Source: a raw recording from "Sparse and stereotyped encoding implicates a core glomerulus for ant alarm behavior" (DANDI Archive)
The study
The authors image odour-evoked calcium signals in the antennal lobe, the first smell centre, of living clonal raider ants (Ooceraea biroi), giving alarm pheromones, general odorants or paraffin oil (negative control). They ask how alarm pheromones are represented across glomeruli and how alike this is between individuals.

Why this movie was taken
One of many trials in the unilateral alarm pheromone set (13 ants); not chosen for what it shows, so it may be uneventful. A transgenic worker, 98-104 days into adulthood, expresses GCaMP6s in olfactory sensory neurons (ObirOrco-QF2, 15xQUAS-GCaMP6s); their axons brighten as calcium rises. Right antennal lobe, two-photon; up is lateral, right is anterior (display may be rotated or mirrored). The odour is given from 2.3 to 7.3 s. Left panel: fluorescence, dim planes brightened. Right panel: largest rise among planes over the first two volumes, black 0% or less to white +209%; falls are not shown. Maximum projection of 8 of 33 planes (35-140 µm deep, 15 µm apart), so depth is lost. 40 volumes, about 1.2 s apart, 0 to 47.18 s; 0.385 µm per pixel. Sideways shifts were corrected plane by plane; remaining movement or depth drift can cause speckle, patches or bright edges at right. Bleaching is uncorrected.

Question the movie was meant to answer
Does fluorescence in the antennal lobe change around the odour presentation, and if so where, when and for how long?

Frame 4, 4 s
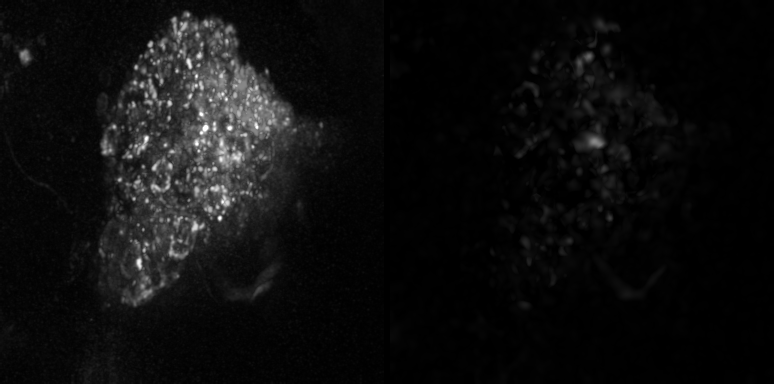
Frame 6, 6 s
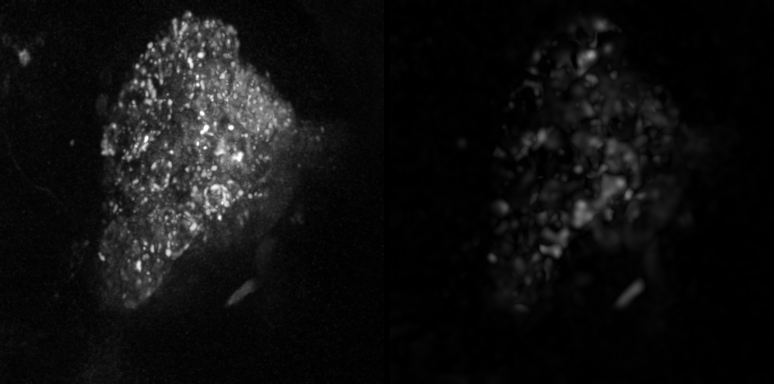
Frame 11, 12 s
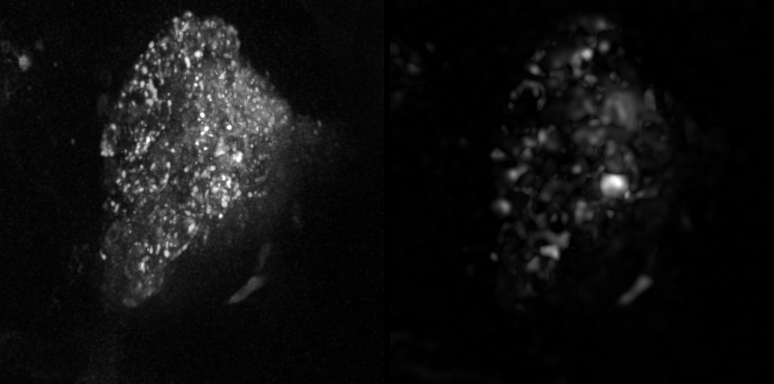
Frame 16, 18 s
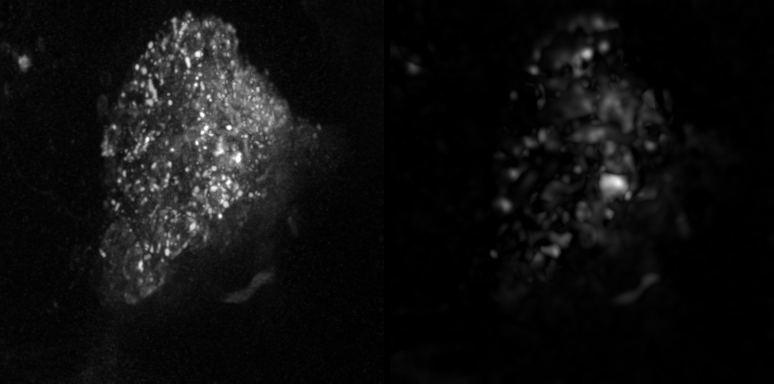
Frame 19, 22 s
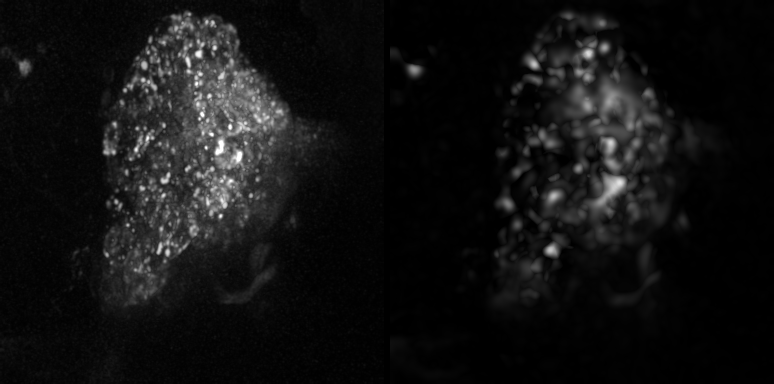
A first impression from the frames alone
One sharply bounded glomerulus-like unit carries almost the whole convincing odour response. Seen: one patch with a flat upper edge is weak at 6 s, jumps at 7-8 s, peaks near 10 s and keeps its place and outline while flecks around it rearrange. It stays strong at 15 s, when most scattered flecks are low, and is absent at 4-5 s and 38 s. Inference: axons sharing one receptor respond to this alarm pheromone at low dose, and input to the rest of the sampled lobe is much weaker or hidden. The same site rises weakly in another trial of this ant (earlier notes).

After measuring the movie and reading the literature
One smell-centre unit answers an ant alarm scent
When a clonal raider ant was given a weak alarm scent, one small, sharply outlined spot in its smell centre brightened far more than anywhere else, and a weaker rise near the same position led in three other recordings of the same scent, in line with earlier reports that few units respond to such scents.

No paraffin oil or no-puff trial was on offer, so odour causation rests on timing and repeats. An ant's antennal lobe has about 500 glomeruli, each thought to collect axons sharing an odour receptor. The first reader saw one such unit answer 0.75% 4-methyl-3-hexanol. The pixels bear out the sight, but not its exclusiveness.

The patch rises from about 15% at 3.6-4.8 s to 148% at 8.5 s and 186% at 9.7 s, stays at or above 130% to 19 s, and is near baseline at 37.5 s; its surround stays at or below 30% to 21 s. It is the brightest smoothed point in 11 of 11 frames from 7 to 17. The fluorescence panel shows the same core brightening.

The main danger is depth drift. It is plain late in the movie and probably contributes at 6 s, when the bright region is broad and a nearby ring outline changes. Across the jump at 7.3-8.5 s the surrounding texture is nearly unchanged. Yet later drift makes steps as large elsewhere, and a maximum projection of 8 of 33 planes could in principle hide a change of plane. Size alone is therefore not proof.

Position is better evidence. The largest mean step lies near this site in 4 of 4 movies of this odour and dose, from at least two ants, within 12 px after registration; in 36 later windows of the same movies it never does. A stricter step agrees in 3 of 4; the failure is the same ant's own repeat. Repeats are weak (+38 to +61%). The 48% movie has a secondary step nearby and a larger one elsewhere; the 4-methyl-3-heptanol movie is dominated by movement.

'Carries almost the whole response' is dropped: a tenth of summed signal lies in the patch box, another site steps +49%, and most planes are unseen. 'Dominant detected response in this trial' is fair. Shared receptor, identity with a named glomerulus and delivery lag are inference.

None of this is surprising. The record's title announces sparse, stereotyped encoding with a core glomerulus. The source paper was not readable, but its sequel, PMC11265976, reports that few glomeruli respond to alarm pheromones, that they are matched between ants by position, and that two had been found in 90-day-old ants. What may remain, a change of dominant glomerulus between 0.75% and 48%, rests on one movie of another ant.

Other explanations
1. Depth drift brings a brighter glomerulus into one of the eight sparse planes. About 10%. For: drift is plain after frame 19; later windows give steps up to +127% in this movie and +139% in the same-ant repeat; ring and patch could lie in different planes, so a steady ring does not prove a steady patch plane. Against: frame-to-frame correlation 0.94-0.98 across frames 6-9; 4 of 4 movies step at the site at about the same time, 0 of 36 later windows do.
2. Mechanical, airflow or solvent response at that site. About 5%. Untested here. The sequel says ants were first checked with paraffin oil for constant baseline (PMC11265976), but in another cohort.
3. Display artefact. Very unlikely as the source of the rise, since the left panel rises too. The squared outline may be partly processing, because the repeat also looks nearly square; a dark seam at rows 169-175 in the left panel also makes a real upper edge.
4. Other responding glomeruli hidden by 15 um plane spacing or movement: compatible with the main reading, and the reason 'almost the whole response' is dropped.

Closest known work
Nearest opened: PMC11265976, same lab, ant line and imaging. Same: few glomeruli respond to alarm pheromones, matched across ants by position and shape; PG_b and PG_a respond in 60- and 90-day-old ants; peak taken at frames 9-14, which fits the timing here. Differs: its imaging used 3% and 48% of 4-methyl-3-heptanone and 4-methyl-3-heptanol; 4-methyl-3-hexanol at 0.75% is not described in the passages read. What is left as new is at most this odour and dose, which the source paper probably covers.
PMC10334690 (tried, not available): the source paper.
PMC9941220 (opened for search terms only): behaviour and chemistry of the species' alarm pheromone; no lobe imaging found with those terms.
PMC2841603 (not opened, abstract): odour imaging in Camponotus fellah; other odours and species.
PMC13733831 (opened, abstract only): spontaneous activity in pupae; not odour responses.

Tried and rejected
Fixed-position trace at a guessed site in the 48% movie gave zeros; the blind step map showed the guess was misplaced, so it is not a negative. A montage of other movies had black right panels from 8-bit overflow; redone. Template alignment of the repeat and of 4-methyl-3-heptanol reached only about 0.6-0.8, so core/surround there cannot decide. Same-ant 4-methyl-3-heptanol at the registered site steps +43%, in the top 4.8% of the lobe, but with a curved streak and many simultaneous larger steps: read as movement, neither repeat nor negative. Automatic landmarks did not always pick the same structure and were not used. My first draft counted three ants among the 0.75% movies; the files name only 'another subject id' for both non-matching ones, so at least two ants is all that can be said.

